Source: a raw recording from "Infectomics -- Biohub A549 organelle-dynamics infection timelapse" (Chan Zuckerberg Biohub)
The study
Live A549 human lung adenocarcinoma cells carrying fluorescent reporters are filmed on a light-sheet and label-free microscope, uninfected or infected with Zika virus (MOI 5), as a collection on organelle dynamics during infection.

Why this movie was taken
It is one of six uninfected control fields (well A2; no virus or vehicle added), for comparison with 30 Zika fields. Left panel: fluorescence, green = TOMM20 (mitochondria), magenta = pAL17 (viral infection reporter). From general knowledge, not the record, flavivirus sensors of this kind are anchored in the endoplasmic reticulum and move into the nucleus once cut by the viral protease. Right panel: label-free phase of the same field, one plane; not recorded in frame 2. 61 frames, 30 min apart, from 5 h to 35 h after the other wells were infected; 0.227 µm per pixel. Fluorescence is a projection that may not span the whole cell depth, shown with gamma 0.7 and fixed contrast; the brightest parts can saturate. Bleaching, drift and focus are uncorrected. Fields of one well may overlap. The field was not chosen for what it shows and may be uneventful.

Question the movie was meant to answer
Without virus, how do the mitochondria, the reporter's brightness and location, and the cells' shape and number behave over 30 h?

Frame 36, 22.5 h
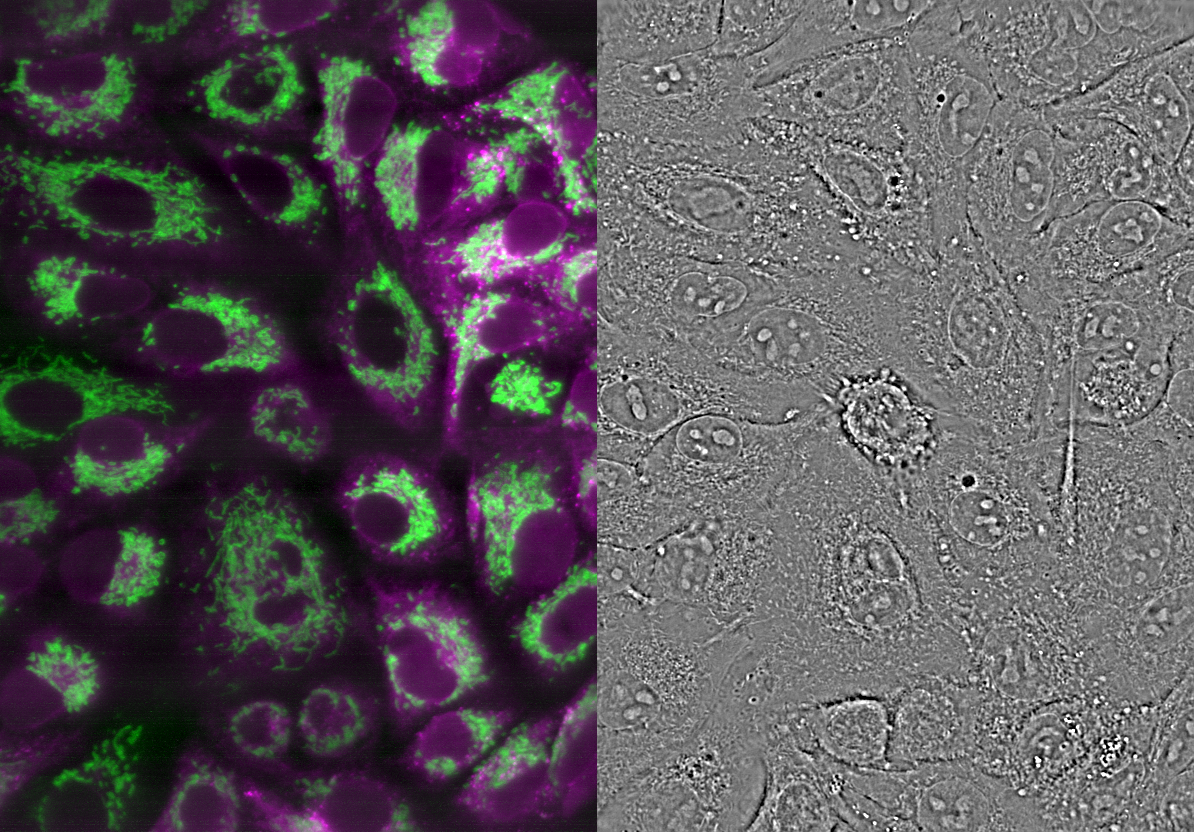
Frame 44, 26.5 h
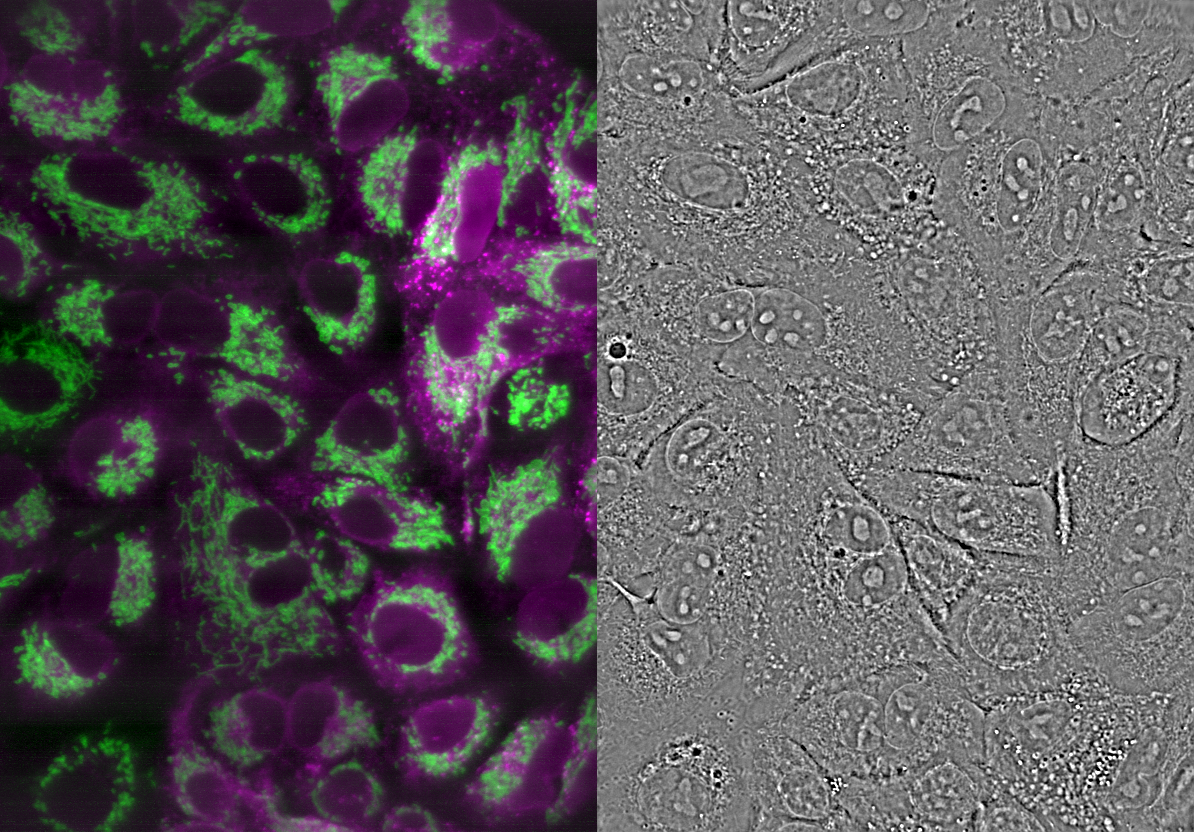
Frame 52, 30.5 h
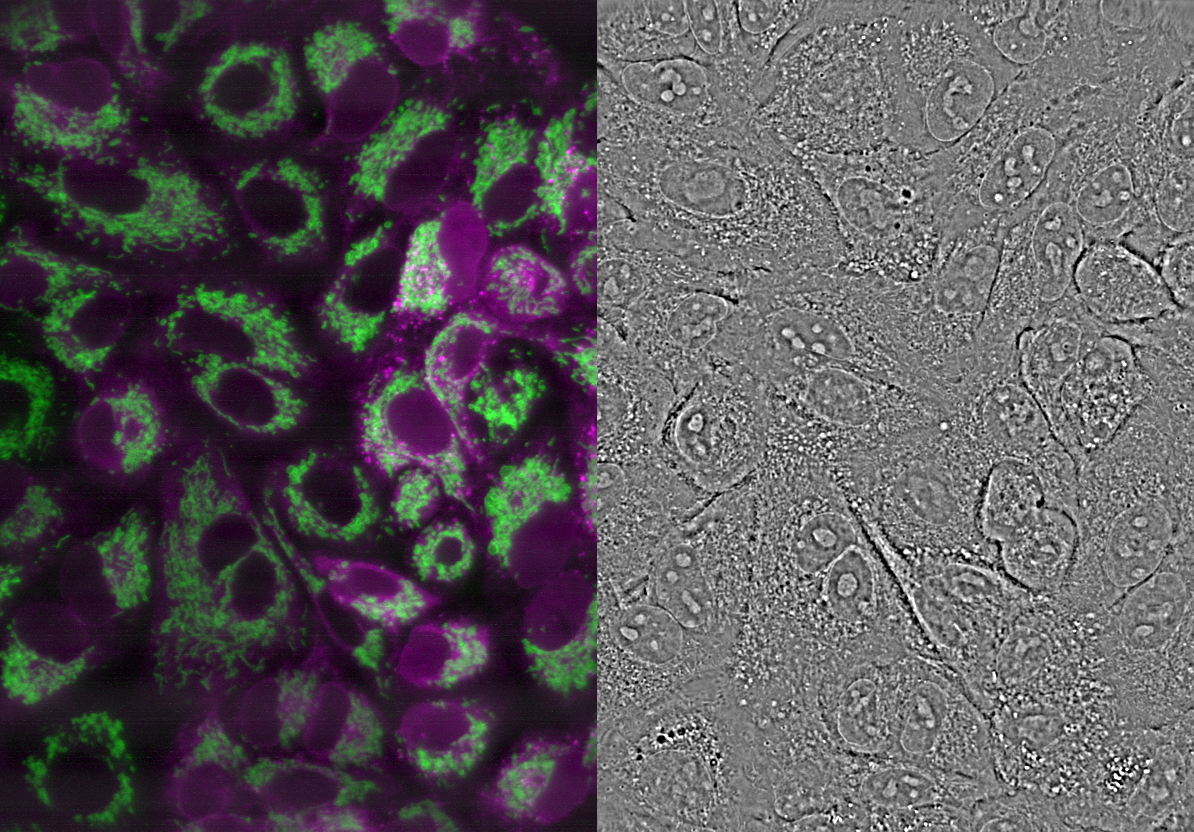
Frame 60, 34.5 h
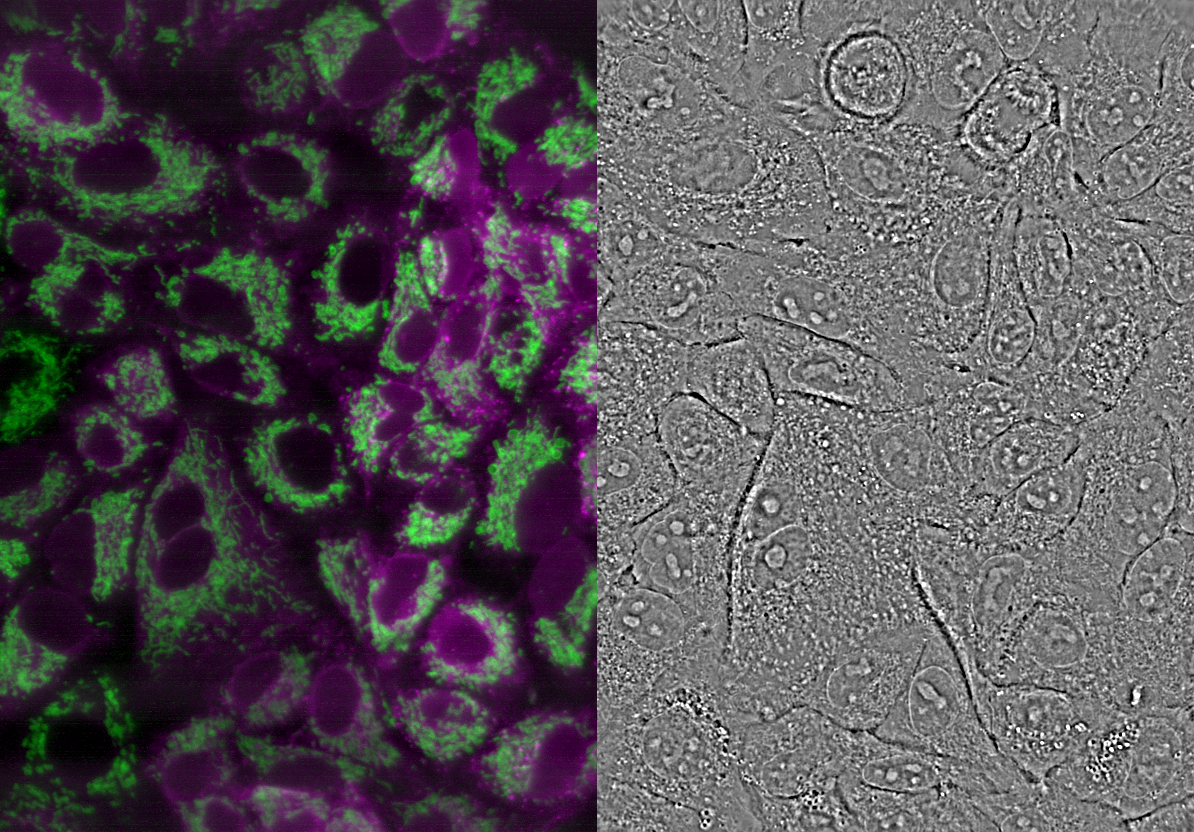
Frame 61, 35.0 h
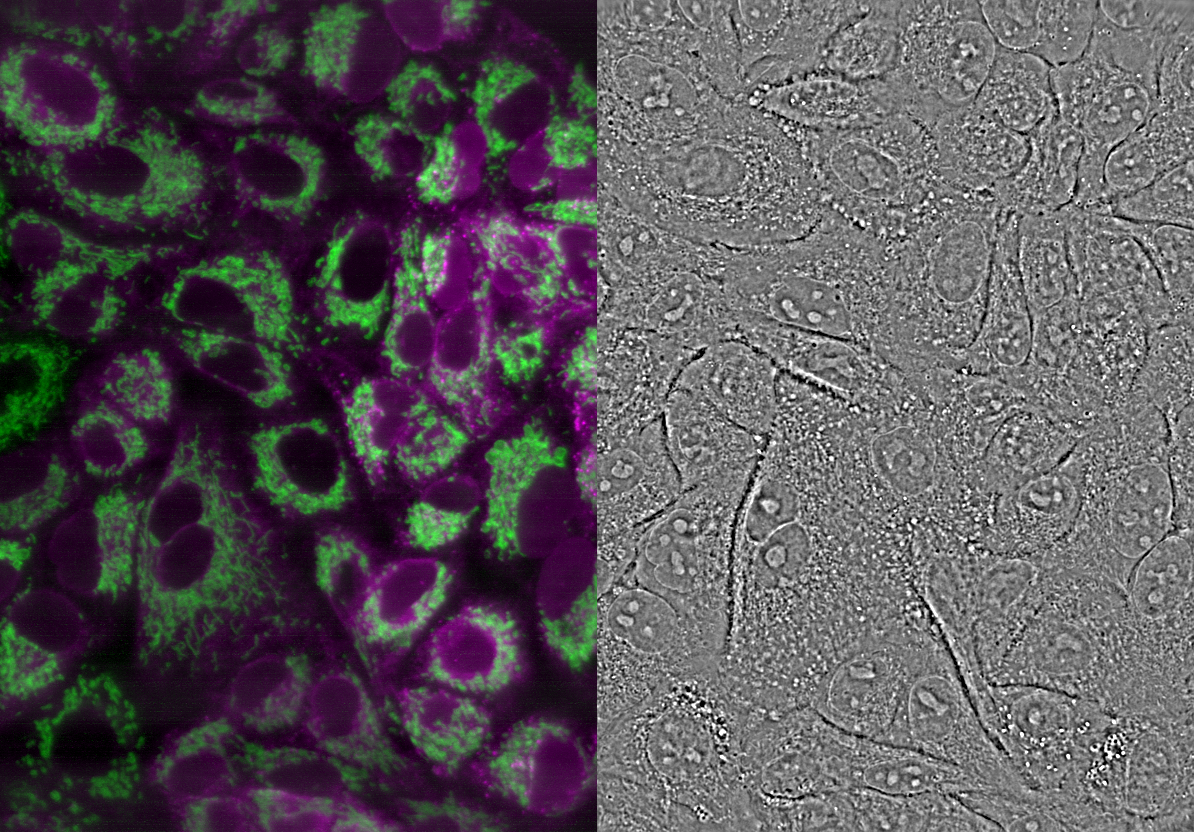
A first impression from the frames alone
Strong, smooth nuclear pAL17 without virus returns in both daughters after mitosis. Seen: one intact nucleus stays conspicuously filled with pAL17 from about 24.5 h. At 33 h pAL17 surrounds a darker centre in the dividing cell, and by 34 to 35 h both daughters show bright nuclei. Known: an uncut ER-anchored sensor should stay out of the nucleus. Inference: return after envelope breakdown argues for soluble reporter that re-enters, perhaps from cleavage by host protease or truncated product at high expression, rather than only overlying ER. Squeezed, thicker nuclei could still contribute. It matters directly for false infection calls.

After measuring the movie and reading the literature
Infection reporter partly fills nuclei without virus
In uninfected lung cancer cells, two followed cells had nuclei about as bright with a Zika infection reporter as parts of their own cytoplasm, and the signal left at division and came back in both daughters, but ordinary neighbours did the same more faintly, and where the signal comes from was not tested.

What decides the matter could not be run: optical sections, a blot for cut reporter, a cleavage-dead sensor and antigen staining. The mitotic test available here went against a large soluble pool in the target cell.

An ER-tethered protease sensor should leave the nucleus dim until a virus cuts it, and most control cells look that way, with a rim and a dimmer interior. One cell on the crowded right differs. From frame 39 its phase-intact nucleus is evenly filled (29-37 units at frames 41-50). A line across it at frame 50 shows no dip, while a neighbour falls from about 42 to 15. The fill is near the cytoplasm's level early (ratio 0.82-0.97) and below it by frames 51-56 (0.68-0.78). The observation is real, though 'strong' overstates it.

At frame 57 the metaphase centre drops from 22.9 to 8.4, and both daughters return to 21-29. A second filled lineage at the edge does the same (25.1, 11.5, about 20). That makes 2 of 2 filled lineages, 4 of 4 daughters. Filled cells were also clear in 1 of 3 other control movies (at least two cells, not followed through division).

The first reader's inference is not established. All 3 ordinary control mitoses also lose and regain nuclear signal (for example 17.7, 8.9, about 14), so return after division is not special. In 3 infected cells with freed reporter, mitosis spreads it almost evenly: centre/ring 0.69-0.91. The target gives 0.29, inside or near the ordinary 0.26-0.38; the second lineage gives 0.52 but is spoiled by puncta. Most of the target's reporter is therefore probably still on membranes. A minor soluble pool diluted into the whole cell would fit the low centre, but ordinary cells drop similarly. One ordinary nucleus (21.5) was also nearly as bright as the target before mitosis.

The projection could have produced part of the effect: membrane above and below a thick, squeezed nucleus would add a smooth-looking signal. I give this about 33%, and a minor soluble leak about 55%. A host protease is untested, as is any link with expression level.

Stray infection is unlikely: the puncta stay and the ratio falls, whereas infected field B_2_0008 reaches medians up to 3.3. Division does not rule it out, since nuclear-positive infected cells divide, and no antigen was stained.

The record is silent. The nearest paper opened, on a sister sensor in clonal A549 cells, reports no nuclear translocation in mock; another warns of out-of-focus nuclear background. What remains new is a description of a few intermediate uninfected cells. The practical point, inferred from so few, is to call infection from a rising nuclear-to-cytoplasmic ratio, not from nuclear brightness alone.

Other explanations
1. Reporter above and below a thick, crowded nucleus, or blur, added by the projection (about 33%). For: projection of unstated type, crowding, metaphase that looks ER-bound, all nuclei carrying some signal, fill below cytoplasm late. Against: smooth texture, no dip at f50, and two bright neighbours in the same crowd keep rims and a dimmer interior (15.8-17.7 and 21.5, about 1.3-1.8 times lower than the target near the same frames).
2. Stray Zika infection (about 4%). Against: uninfected well; puncta persist; N/C falls, not rises. Division does not exclude it: nuclear-positive cells in infected wells divide. No antigen stain.
3. Autofluorescence or bleed-through (about 5%). Against: green is low in the nucleus and the mitotic centre loses the signal. No unlabelled control.
4. Cleavage by a host protease: a sub-case of the best explanation, untested (about 15%).

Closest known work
Nearest, PMC5850402 (passages opened): ER-tethered NLS-GFP Zika reporter in clonal A549 cells, filmed live; uninfected cells cytoplasmic and no nuclear translocation in mock. Same sensor type and cell line; differs in being clonal, and the passages describe neither partly filled mock nuclei nor mitosis.
PMC9640912 (passages opened): FlavER in U2OS; mock shows no increase in nuclear reporter, and no cut fragment with inactive protease; non-specific mCherry proteolysis noted.
PMC12336820 (passages opened): same family; nuclear signal rises with dengue.
PMC11203561 (passages opened): PLpro sensor; no cleavage without protease, but out-of-focus light gives nuclear background in resting cells, supporting rival 1.
PMC7289584 (search result only, not opened): nuclear envelope reassembly; re-entry of nuclear proteins after mitosis is established knowledge.
Left as new: only the description of these few intermediate uninfected cells and their return through division.

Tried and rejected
Rate of filled nuclei from automatic segmentation: too few and partly misdrawn masks. 'Returns after mitosis' as proof of a special pool: rejected, 3 of 3 ordinary control mitoses do it. Reference-nucleus readings in checks at fixed coordinates: not used, as cells moved. Following the cell before f39: it enters from the edge, so the onset is unknown. Overlap: best edge correlation of the main movie with others 0.42-0.58 versus 0.86-0.88 for the overlapping pair, so A_2_0008 cells are unlikely to be the same cells.

